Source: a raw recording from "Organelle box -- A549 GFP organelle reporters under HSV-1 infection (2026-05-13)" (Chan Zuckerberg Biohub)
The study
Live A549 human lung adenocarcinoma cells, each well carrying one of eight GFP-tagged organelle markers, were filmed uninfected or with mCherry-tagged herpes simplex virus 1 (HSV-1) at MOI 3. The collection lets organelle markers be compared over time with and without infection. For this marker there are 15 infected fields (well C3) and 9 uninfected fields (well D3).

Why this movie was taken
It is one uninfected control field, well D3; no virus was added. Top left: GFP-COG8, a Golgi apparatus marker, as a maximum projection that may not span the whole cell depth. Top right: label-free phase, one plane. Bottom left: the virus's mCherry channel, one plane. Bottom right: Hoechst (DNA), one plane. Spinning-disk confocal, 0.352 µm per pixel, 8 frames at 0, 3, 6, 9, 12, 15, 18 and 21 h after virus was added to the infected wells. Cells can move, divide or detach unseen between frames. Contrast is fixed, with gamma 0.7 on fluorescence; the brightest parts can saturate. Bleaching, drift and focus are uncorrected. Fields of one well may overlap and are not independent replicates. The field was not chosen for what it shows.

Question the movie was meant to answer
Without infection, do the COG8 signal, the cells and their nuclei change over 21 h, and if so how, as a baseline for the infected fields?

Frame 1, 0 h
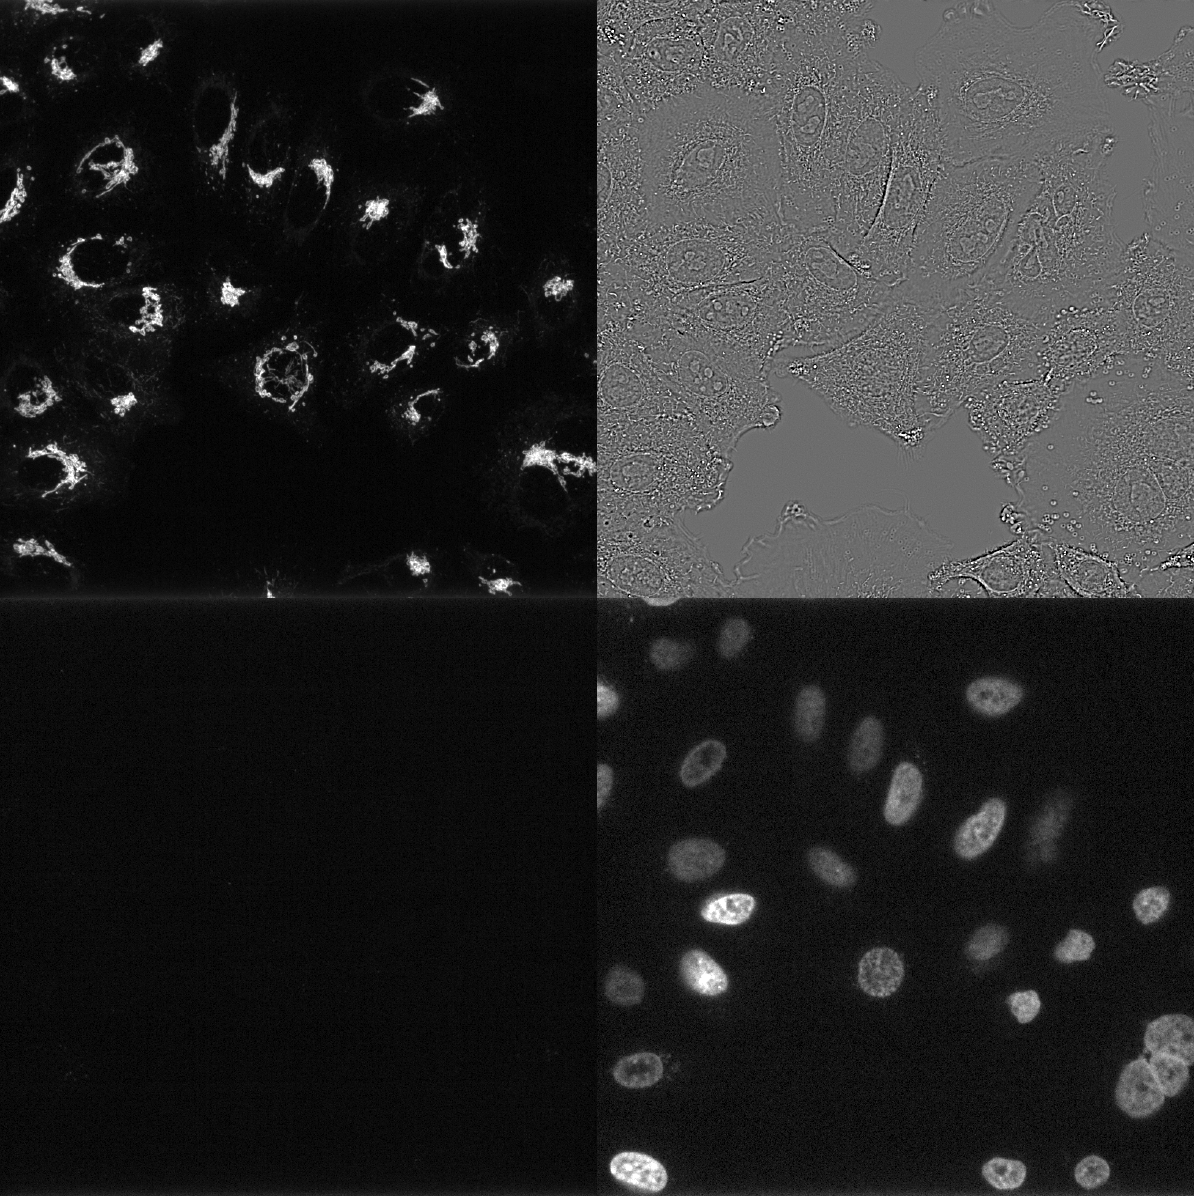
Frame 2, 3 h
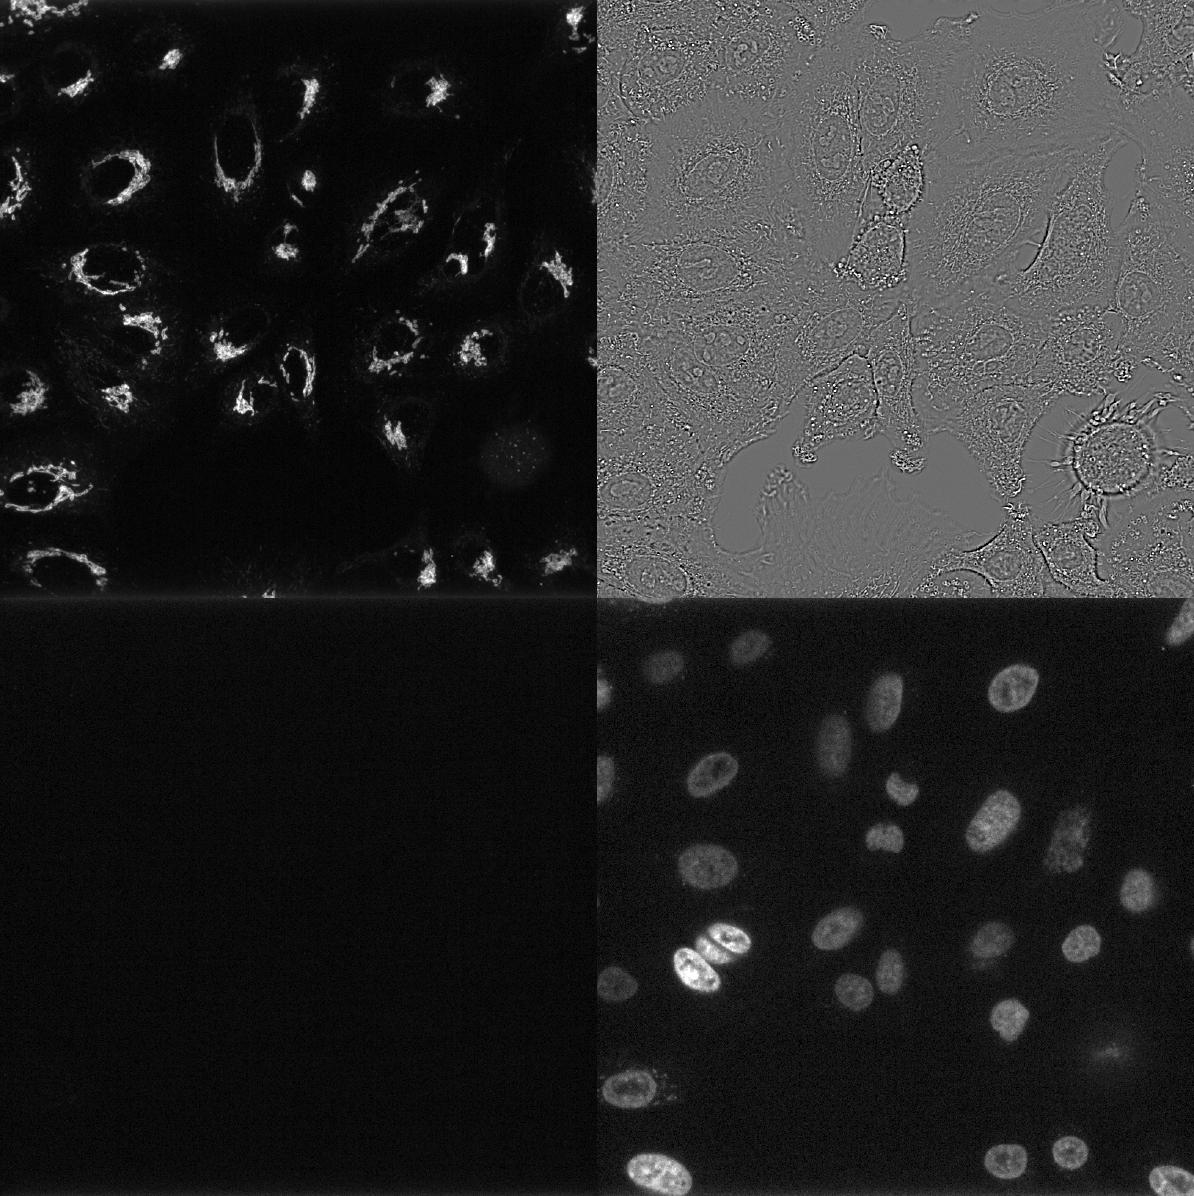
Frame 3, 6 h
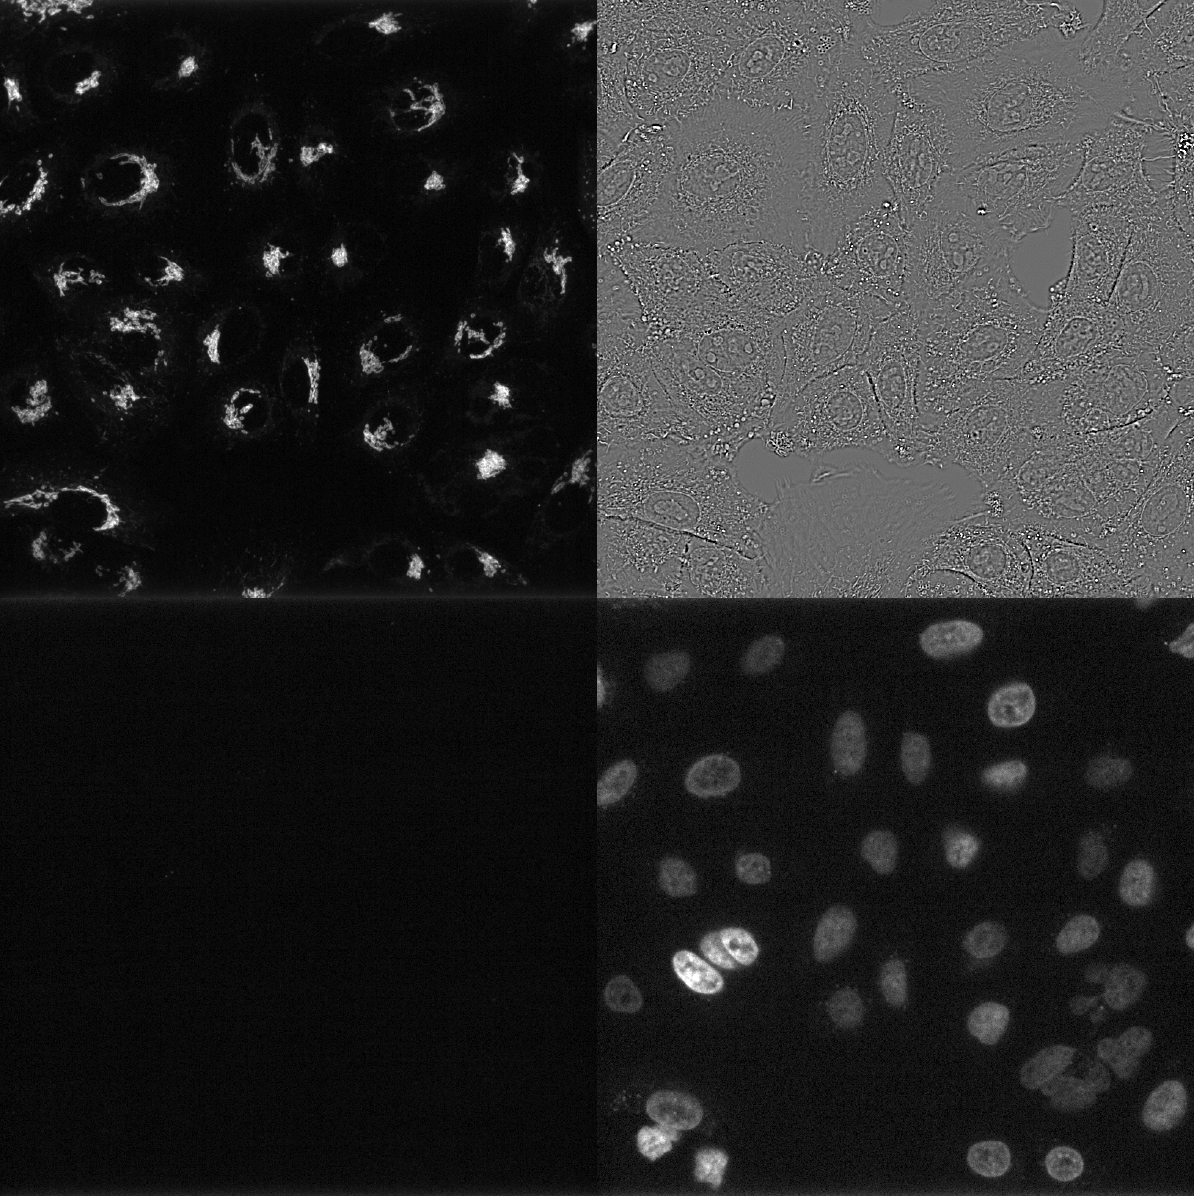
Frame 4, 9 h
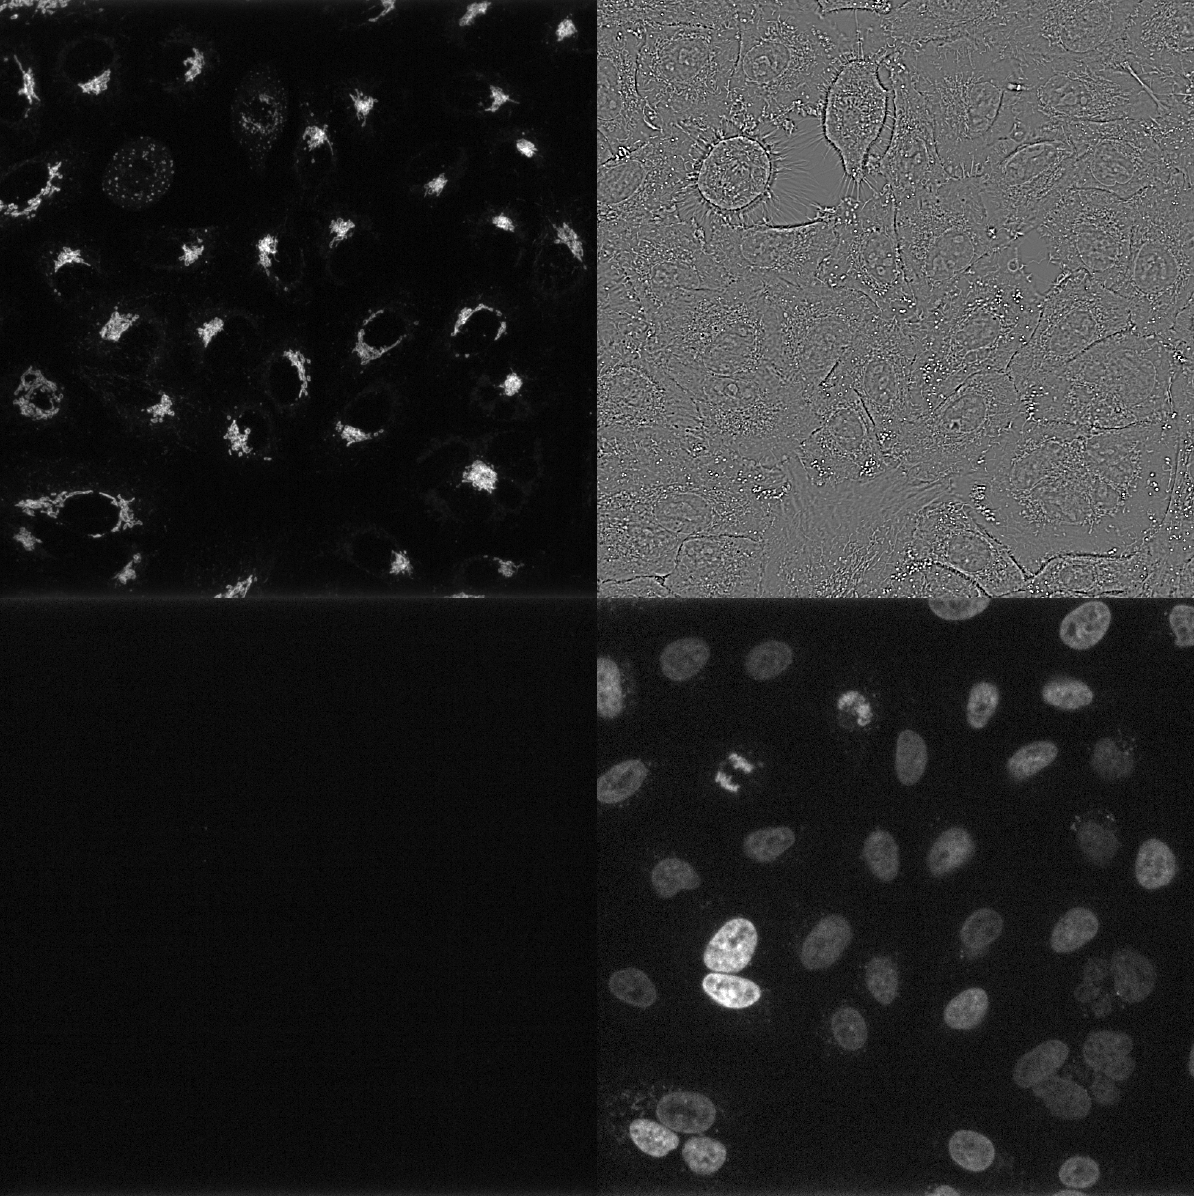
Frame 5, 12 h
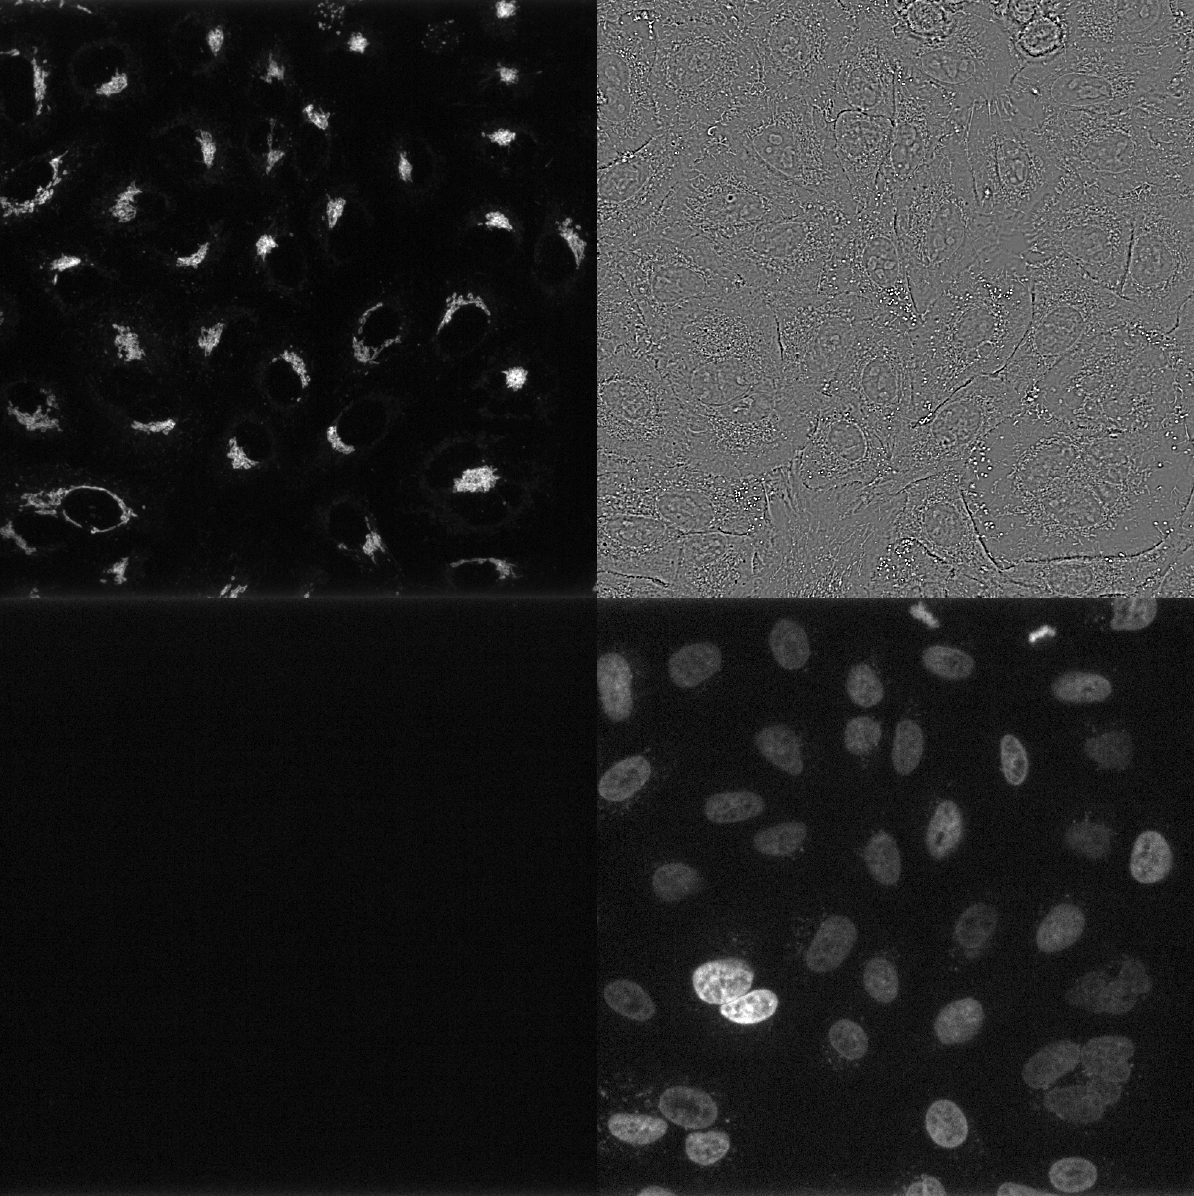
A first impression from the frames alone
A probable multinucleate cell divides in two, and about 15 h later the boundary between its daughters disappears. Seen: three touching nuclei at 0 h are gone at 3 h, when a very large round cell on retraction fibres occupies this area with only a faint, blurred bar of DNA. From 6 h two clusters of misshapen nuclei lie on either side of a phase boundary, which is still visible at 18 h. At 21 h the clusters are crowded together inside what looks like one outline. Known: multinucleate cells often enter mitosis with all nuclei together, and cytokinesis can regress when chromatin or an unsevered bridge remains between daughters. Inference: a furrow or bridge that lasts many hours and then fails would be unusually late. Fusion of sisters, or one cell sliding over the other, fits equally well. If real, it is a cycle of multinucleation, partial reduction and renewed multinucleation in uninfected cells. It would also matter as a baseline, because HSV-1 can cause cell fusion.

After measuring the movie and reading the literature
Giant cell divides; daughters later crowd together
In one uninfected culture field, one very large lung cancer cell with several nuclei divided into two, and 12 to 18 hours later the nuclei of both daughters lay packed together inside what looks like one outline, although the movie cannot show whether the two cells really merged.

The decisive test, whether the two daughters share cytoplasm at 21 h, cannot be run: there is no membrane or cytoplasmic marker and no later frame. The measurement that comes nearest did not settle it. Between neighbouring nuclei elsewhere in this movie, half of 56 pair-frames show no more line than the 61st percentile of random paths, 10 of 15 at 21 h, and the giant pair still scores 0.84 at 21 h under that geometry. An earlier version had given a fall to the 61st percentile, and a simpler filter saw no change. So the disappearance of the boundary is an impression by eye.

The rest of the sequence is in the pixels, for one cell. At 0 h a large flat cell at the right edge holds three touching nuclei. At 3 h it is replaced by a large round cell with a blurred DNA bar and COG8 dispersed into dots, as expected of a mitotic Golgi. At 6 h two clusters of misshapen nuclei, each with its own main Golgi mass, flank a phase line. The split is unequal, about 1:2.6 by Hoechst. A multipolar division is possible, but no spindle was seen, and total Hoechst is not conserved from the parent, so a third daughter is not excluded.

The clusters stay 4 to 10 µm apart in five frames, with a strong line between them. At 21 h they abut as one Hoechst component whose intensity matches both clusters at 18 h (192.6 against 189.4). By eye one granular zone and one lamella surround all nuclei, while two Golgi masses remain apart.

Merger and close packing of two cells are about equally likely. If they merged, late regression of cytokinesis and sister fusion cannot be told apart. The single phase plane could itself have hidden a boundary.

No second case was found by eye in three other uninfected fields of this well or two infected fields. The record has no paper.

Such events are known. In chrysotile-treated RPE-1 and LC-HK2 cells, about a fifth of mitoses regressed after 4 to 16 h in cytokinesis, and multinucleate cells divided and often re-merged (PMC4891019). A delay of 12 to 18 h is therefore not clearly unusual. What is left as new is one possible case in untreated A549.

Its use is as a caution. Multinucleate cells exist here without virus, and their nuclei can come to lie together, so counting touching nuclei alone should not be taken as virus-induced fusion. Filming every 5 to 10 min with a membrane marker would decide.

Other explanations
1. Two separate cells pressed together or partly overlapping, boundary out of the phase plane. For: two Golgi masses; lines often undetectable between ordinary neighbours; residual line score at 21 h. Against: no line seen crossing the surrounding lamella, one granular ring. About 0.45.
2. Late regression of incomplete cytokinesis. For: a published outcome at 4 to 16 h after abnormal divisions (PMC4891019). Against: no bridge or midbody resolved. About 0.27. This includes the extreme form in which the line was only a furrow or fold and the cell was never fully cut; against that form, the line is strong in 5 of 5 frames.
3. Fusion of fully separated sisters. Same evidence, also in that paper. About 0.23.
4. Mis-tracking at 3 h, or focus or display artefact. Against: same place, parent gone, large size, multi-lobed dim clusters afterwards; Hoechst total agrees between 18 and 21 h. Together about 0.05.

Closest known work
PMC4891019 (opened at passages) is the nearest. Chrysotile-treated RPE-1 and LC-HK2 cells: about 20% of mitoses regressed to one cell with more than one nucleus after 4 to 16 h in cytokinesis; in some the bridge seemed resolved but daughters approached and fused; multinucleate cells divided in multipolar fashion, often followed by fusion. Same: sequence and interval. Differs: fibre treatment and other cells. Left as new: one possible case in untreated A549.
PMC6721694 (opened at passages): heat-stressed MGC-803 and MCF-7; spontaneous cytokinesis failure in about 0.3 and 0.4% of controls.
PMC13047055 (opened at passages): daughter re-coalescence with chromatin bridges in engineered mouse cells.
PMC2669054 (opened at passages): myxofibrosarcoma lines become multinucleate mainly by division failing from telophase to cytokinesis, not many hours later.
PMC9957731 (opened at passages): ovarian giant cancer cells whose inner cells lose their membranes and whose nuclei fuse.
PMC6199859 (opened at passages): A549 giant polyploid cells after staurosporine; no sister re-merger in the passages read.

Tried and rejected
- Ridge-path test: no discrimination between 18 and 21 h.
- Oriented-line test: fell to the 61st percentile at 21 h, but with centre-to-centre geometry stays at 0.84, and half of 56 control pair-frames lie at or below 0.61. It supports a line at 6 to 18 h, not its absence at 21 h. As a positive control it also failed partly: hand-placed strips on the cell's outer edges at 21 h scored 0.75 and 0.0, though placement was rough.
- Chromatin bridge at 6 to 18 h in stretched Hoechst: none seen; a thin thread would be missed in one plane.
- Hoechst conservation from parent to daughters: fails (393 at 0 h, 175 at 6 h; reference median 53 to 48). Single-plane sampling, shape change, the image edge or a third daughter leaving the field could explain it, so parentage of exactly two daughters is not proved.
- Processing: gamma and fixed contrast cannot create the change of position. The COG8 projection hides whether the Golgi masses lie at different depths. Single-plane, filtered phase could hide a boundary, so it could have produced the apparent single outline.
- Second cases in five other movies: none.

